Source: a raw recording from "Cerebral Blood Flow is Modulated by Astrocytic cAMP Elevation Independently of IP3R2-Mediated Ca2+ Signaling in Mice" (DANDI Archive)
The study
The authors ask whether a rise in cAMP in astrocytes, the cells that wrap the brain's blood vessels, changes vessel diameter in mouse cortex, and whether this needs calcium release through IP3R2. Some mice carry bPAC, a blue-light-driven enzyme that makes cAMP, in astrocytes; whisker stimulation is one of the comparisons.

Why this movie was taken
It is one of several control-group recordings with 2 min of whisker stimulation. Female C57BL/6j mouse, 12 weeks, ketamine-xylazine anaesthesia; somatosensory cortex from above, one-photon macroscope, 560 nm excitation. Albumin-mScarlet labels plasma, so surface vessels are bright. Left: fluorescence. Right: smoothed change from the first 20 s (grey none, white brighter, black dimmer; -5% to +5%). Bright lines along both walls mean widening, dark lines narrowing, one of each movement; slow, even brightening of all vessels can come from background bleaching. 160 frames, 0 to 318 s, 2 s apart, each averaging 10 raw frames, so faster events are blurred. Sideways shifts were corrected and broad brightness changes divided out. Stimulation start is not stored; scale is not recorded; the view may be rotated or mirrored. The recording was not chosen for its content and may be uneventful.

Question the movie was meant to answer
Does the diameter of any surface vessel change during a recording with whisker stimulation, and if so which vessels, when and in which direction?

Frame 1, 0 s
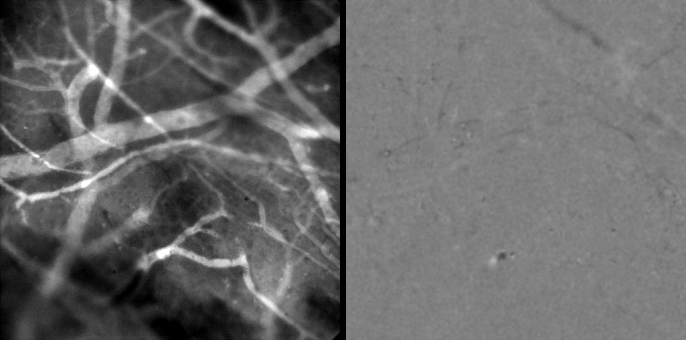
The surface vessels of somatosensory cortex are filled with albumin-mScarlet, so the signal marks the plasma column inside each vessel rather than its wall. Broad, blunt-sided trunks, including the one crossing the whole field, are probably veins draining the cortex. The narrower, sharply outlined vessels that arch beside and cross over them are probably pial arteries; one thin, straight vessel crosses the trunk and joins the crown of the arching artery, so it is probably its branch. Flow direction, which would settle this, is not visible.

Pial arteries are ringed by smooth muscle that sets their calibre. In other work, active neurons, astrocytes and endothelium relax this muscle during whisker stimulation through potassium, nitric oxide and other signals, and dilation spreads upstream to the surface. In ketamine-xylazine mice given forepaw stimulation, arteries dilate within seconds, whereas veins fill slowly and less, and spontaneous breathing makes the response smaller and slower [PMC7317444]. This control recording tests that native coupling, as a comparison for astrocytic cAMP driven by bPAC.

The network is now close to its resting calibre. The change map is nearly flat, as expected inside its own reference period. The clearest dark streak fills the lumen of the slender branching vessel entering at the top edge, without lines on its two walls, so it more likely reflects passing red cells, which exclude albumin, than narrowing.

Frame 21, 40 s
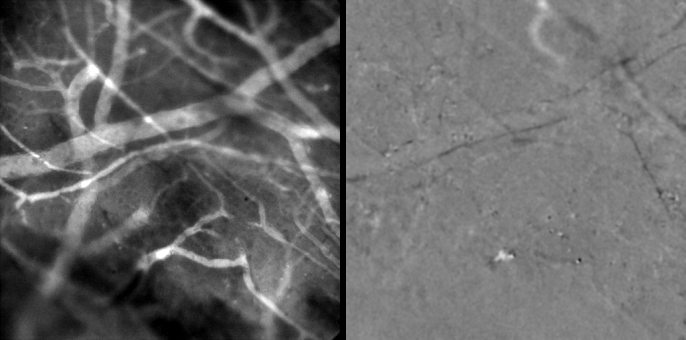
No surface artery has dilated yet. The clearest change is in what flows through the vessels near the top edge: one straight segment brightens along its lumen by 20-26 s while the junction above it and the start of the curved side branch dim; then the straight segment dims and the curved branch brightens by 34-40 s. Red cells exclude albumin and absorb excitation light, so probably plasma-rich blood is being directed into different branches at their junction, without the walls moving. The lengthwise bright and dark bands in the trunk farther along fit blood streams running side by side, as in converging veins.

The large crossing trunk dims along one wall at 20 s, and along that wall and part of the other at 40 s, when the descending vein beyond the arch dims too. The trunk is then only about 1% narrower than at the start, and between those times it recovers, so this is at most a small, shared dip in venous filling. The arching artery begins to darken at its crown, where its straight branch joins, by 26 s; no bright paired wall lines appear, so nothing here suggests a whisker response.

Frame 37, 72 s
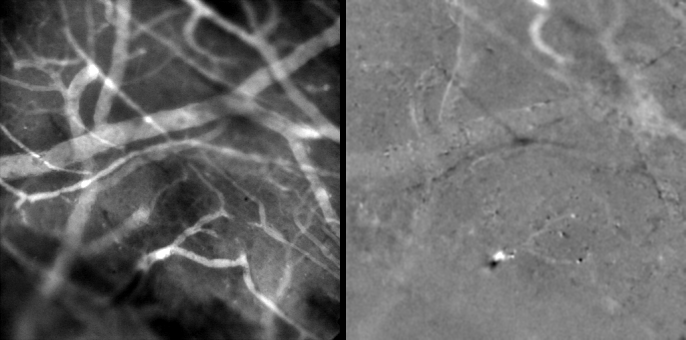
The arching artery is changing, but dilation is not what it shows. The dark line at its crown strengthens and spreads over the limb beside the trunk and, by 72 s, along the thin straight artery that joins there. The arch's lumen signal near the crown has fallen about 6% and its outline has hardly moved. Slight smooth-muscle constriction could do this, since a very thin vessel would dim as one line, but so could more red cells in the lumen. A faint bright line below part of the arch adds slight displacement.

The vein joining the large trunk starts to fill. From about 50 s one of its walls brightens and moves outward while the other stays still, so it is roughly 2% wider by 72 s. Outward movement of one wall alone fits widening better than a shift. The large trunk's dark wall lines largely fade, and its calibre is back at or just above its starting value.

The lower branched vessel gains faint bright lines along its branches by 62-72 s, without a clear change in width.

Near the top edge, plasma-rich blood probably still favours the curved branch, which keeps brightening. Two bright spots beside the nearby trunk at 50-62 s give way to a diffuse glow by 72 s. Changing plasma streams may contribute, but the blurred spread leaves its source uncertain.

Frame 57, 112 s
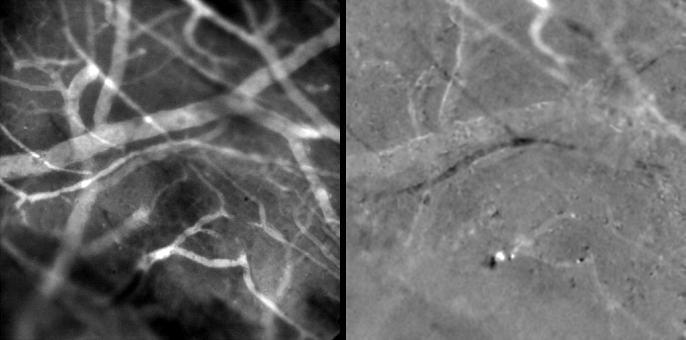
The veins widen slightly, led by the vein that joins the large trunk. By about 88 s this vein is some 4-6% and the trunk 2-3% wider than at the start; afterwards the trunk eases to about 1% or less while the joining vein stays near 3-4% wider. At 88 s the trunk's two walls move apart, so this is a change of calibre and not only displacement. Thin-walled veins probably fill because inflow or drainage pressure has risen. Slow venous filling is also how veins answer prolonged sensory stimulation under ketamine-xylazine [PMC7317444], but no stimulus mark ties it to the whiskers here.

The arching artery keeps changing slowly, and still not toward dilation. Its dark line deepens and lengthens, running by 106-112 s from the crown well down one limb and a short way along the other, while the faint bright line persists on the opposite side of part of the arch. The lumen is displaced, but displacement alone would not dim it; near the crown its signal is now down by about a tenth, so slight constriction or more red cells must be added.

Near the top edge, plasma-rich blood still fills the curved branch, while the neighbouring straight segment darkens again from about 100 s, probably with more red cells. The trunk's glow there waxes and wanes, then forms a lengthwise streak by 112 s, supporting shifting plasma streams.

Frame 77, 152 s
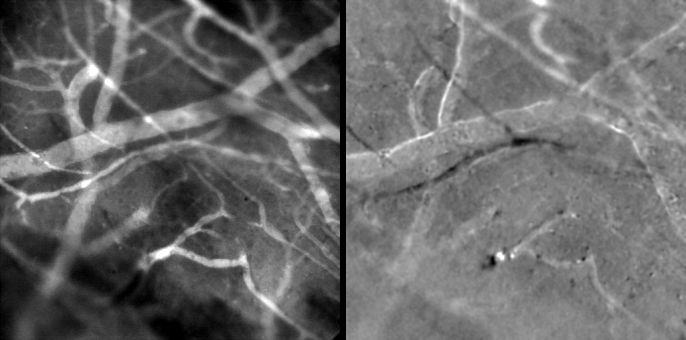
The veins, not the arteries, show the largest wall changes here, and they are probably filling and emptying together. One wall of the large trunk, of the vein joining it, and of the descending vein beyond the arch brightens together around 122-126 s, largely fades by 138-146 s, and returns more strongly at 152 s. The trunk is about 2-3% wider at 122-126 s, back near its starting calibre or slightly below it at 144 s, and wider again at 152 s. Its two walls move apart and then together, which tissue movement or a small residual shift would not do; some displacement is superimposed, since the bright walls lie mostly on comparable sides. The joining vein stays 3-5% or more above its starting calibre throughout, so the swings ride on a sustained venous filling that is clearest in this vein.

The arching artery follows none of these swings: it keeps its dark-bright pair and dims only slowly, so there is still no dilation.

Near the top edge, blood streams rearrange again: the dark straight segment partly recovers by 138 s, the curved branch dims slightly near its origin, and the long vessel beside it brightens along its lumen without widening, probably carrying fewer red cells.

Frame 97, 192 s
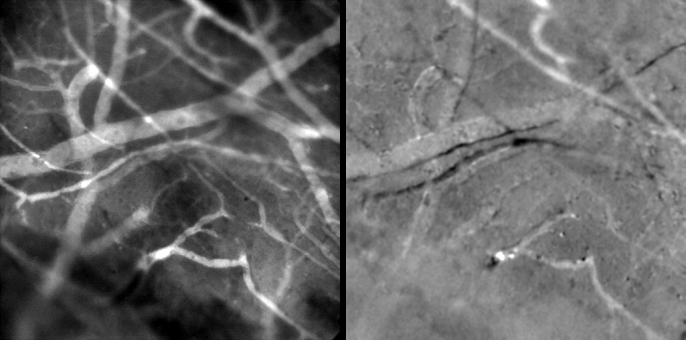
The veins empty abruptly. They stay moderately full through 166-180 s, then between 184 and 190 s the large trunk loses 3-4% of its width and the joining vein about 7%, so both end 2-4% below their starting calibre. Both walls of each vein move inward: the bright outer wall lines vanish and a dark line appears along the trunk's wall facing the arching artery, while beyond the crossing the trunk has partial dark lines on both sides. This is the fastest and largest calibre change so far, and a shift would not produce it.

The joining vein had been distended for about 100 s. Other control recordings, from different mice, show veins narrowing at the same 184-188 s, strongly in one and weakly in two more. The end of whisker stimulation is therefore a plausible cause: when the evoked inflow stops, passive, thin-walled veins would deflate. The stimulus time is not stored, so this remains an inference, and an arterial dilation feeding the filling has not been seen.

The arching artery does not share the fall. It keeps its dark-bright pair and continues its slow dimming, so it still has not dilated. Near the top edge, the curved branch and its long neighbour stay bright, suggesting sustained plasma-rich streams.

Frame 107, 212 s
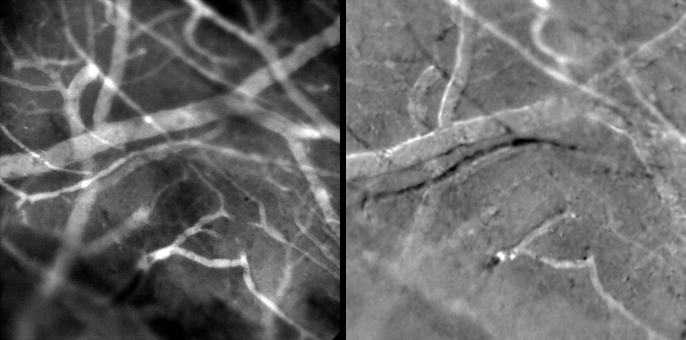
The veins refill over about 20 s, reversing the sudden emptying. The large trunk's outer wall and one wall of the joining vein brighten from 198 s, ease at 202 s, and are brightest at 212 s, while the dark lines on their opposite walls thin or fade. The trunk beyond the crossing follows the same pattern, and the vein running down from it gains a bright wall. From their low point at about 190 s the trunk and joining vein regain some 4-6% of their width, ending slightly above their starting calibre. Outward change on both sides supports real venous filling, probably passive, as in a recovery after an undershoot. The bright walls still lie mainly on comparable sides, so some tissue displacement is superimposed.

The arching artery keeps its dark-bright pair almost unchanged, so the veins are refilling without visible arterial dilation.

A glow beside the vessel trunk near the top edge appears at 196 s, peaks at 198-200 s, spreads by 202 s and largely fades by 212 s. It resembles the 50-72 s episode. Its quick fading argues against lasting albumin leakage; a passing plasma-rich bolus in a blurred, deeper vessel is one guess.

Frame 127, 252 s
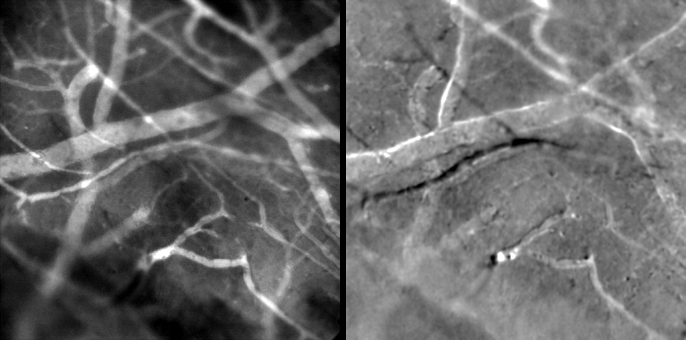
The veins empty slightly again and then refill abruptly, which strengthens the case for a recurring venous volume fluctuation. After 212 s the bright walls of the large trunk, the joining vein and the descending vein fade, and they stay weak through 226-238 s while the trunk's opposite wall is darker, especially beyond the crossing. Between 246 and 252 s all three veins brighten again. Near the crossing the trunk is now bright along both walls, the clearest sign so far of real, though small, widening.

The arching artery's dark line hardly changes during this refilling, so a whole-field shift explains it poorly and arterial dilation is not evident. The veins are probably yielding passively to drainage pressure or inflow; the irregular repeats look more like slow spontaneous fluctuation than one sustained whisker response.

Near the top edge, the trunk's narrow plasma streak broadens into a diffuse glow, with a bright patch at its junction by 246-252 s, probably as converging streams shift and mix.

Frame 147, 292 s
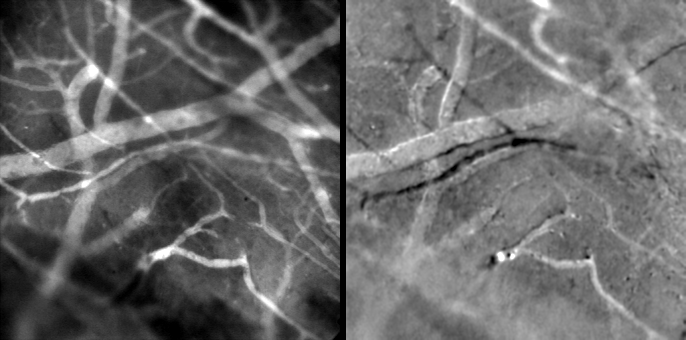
The veins empty, briefly refill and empty again, so the venous fluctuation continues rather than settling into a sustained dilation. After 252 s the bright walls of the large trunk and descending vein fade, and by 266-272 s a dark line marks one wall of the trunk beyond the crossing, while its wall facing the arching artery darkens. At 286 s the bright walls return, most sharply on the descending vein, then largely fade by 292 s as the dark lines come back. The joining vein's bright wall weakens but persists. Loss of brightness on both trunk walls near the crossing fits slight narrowing, probably a passive response to drainage pressure or inflow, with some displacement remaining.

The arching artery's dark-bright pair barely changes, so no arterial dilation accompanies these swings.

The lower branched vessel brightens more evenly along its lumen, more consistent with background bleaching or fewer red cells than widening. Near the top edge, the trunk's plasma-rich glow shifts along its length, while the curved branch stays bright.

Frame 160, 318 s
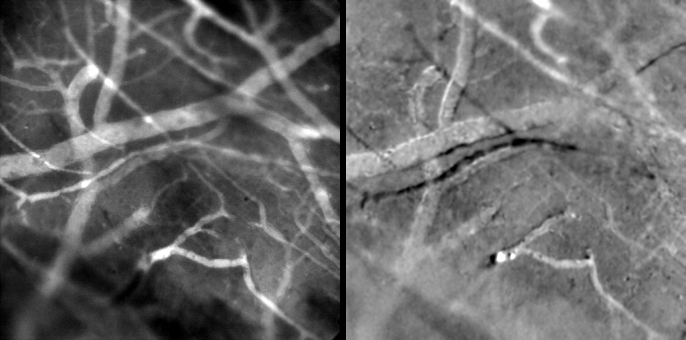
The veins refill once more, hold for over ten seconds and then empty. By 296 s the large trunk's outer wall, the joining vein and the descending vein have brightened, while the dark line on the trunk's opposite wall fades, especially beyond the crossing. A pure sideways shift should deepen that line, so a small real widening, about 2-3%, is likelier. The bright walls persist, weakening, to 314 s; by 318 s they have largely gone, the dark lines return and the trunk is at or below its starting width.

The arching artery does not follow, so no artery visibly dilates by the end of the recording. Near its crown the lumen signal has lost about a quarter of its starting brightness and its outline is some 5% narrower, with a small sideways shift as well. Displacement alone would not dim it, so slow constriction, perhaps with more red cells in the lumen, is likelier than movement by itself.

These repeated venous swings are probably passive changes in drainage pressure or inflow, perhaps following slow changes in ventilation or blood pressure under anaesthesia; individual breaths would be averaged out. Without a stimulus time, this swing cannot be credited to the whiskers.

The trunk near the top edge regains its lengthwise plasma-rich streak at 310 s, then fades by 318 s, so its streams keep shifting independently of venous calibre.

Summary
Pial arteries set blood supply through their smooth-muscle tone, while thin-walled veins drain the cortex and yield to pressure. Albumin-mScarlet marks the plasma between them, so it reports both calibre and how much of the lumen red cells occupy. Near the top edge, plasma-rich blood was probably rerouted at a junction from about 20 s, and the curved branch stayed bright from 34-40 s onward. The arching artery darkened from about 26 s, first at the crown where its straight branch joins, and kept dimming slowly until about 250 s; near the crown it ended about a quarter dimmer and about 5% narrower on one limb, with a small displacement. The veins behaved differently. The joining vein widened from about 50 s and stayed some 3-6% wider from about 80 to 184 s. The trunk widened 2-3% in pulses at about 88, 122 and 152 s. At 184-190 s trunk and joining vein abruptly narrowed by 3-7%, with both walls moving inward. They refilled by 212 s and swelled again at about 252, 284 and 296-310 s, emptying in between and by 318 s.

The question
Yes for the veins, no for arterial dilation. The large trunk, joining vein and descending vein change calibre together by a few percent; the trunk's walls move apart and together, so this is not just displacement. The clearest event is the narrowing between 184 and 192 s; 88, 152 and 252 s show wide states. No surface artery dilates; the arching artery probably narrows slowly. The stimulus time is not stored. However, veins in control recordings of other mice widen suddenly near 64-70 s (clearly in two, briefly in a third) and narrow at 184-188 s (strongly in one, weakly in two). Those times are about 2 min apart, the stimulus length, so stimulation probably ran from roughly 65 to 185 s. On that reading the sharp fall here may mark stimulus offset, and the joining vein's distension may be partly evoked, although its rise was gradual and began before 65 s. Similar swings after 200 s show that spontaneous fluctuation is nearly as large. Events shorter than 2 s would be blurred.

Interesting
1. The veins deflate abruptly at 184-190 s (compare 180, 192 and 212 s) without an arterial step. Loss of stimulus-evoked inflow could let distended veins collapse and then refill; a pressure or ventilation change is the alternative. I am confident of the narrowing and moderately sure of the stimulus link. Recordings with a stimulus mark, sham trials, respiration and blood pressure would test this.

2. Outside that event, the veins fill and empty every 30-40 s or so (88, 122, 152, 252, 284 s) while the arching artery shows no matching swing. Slow changes in drainage pressure, or dilation of arterioles too deep to see, could drive passive filling. I am confident of the fluctuation but unsure of its cause. Two-photon diameters of penetrating arterioles and veins, recorded together, would separate these.

3. The arching artery and its straight branch dim progressively (72, 152, 252, 318 s) while the veins brighten. Slow constriction, more red cells or a local depth change could explain it; the outline narrows slightly near the crown, whereas simple blur would widen it, and the straight branch dims about a tenth without clear narrowing. My confidence in constriction is moderate for the arch and low for the branch. Cross-sectional two-photon imaging with labelled smooth muscle and red cells would separate these.

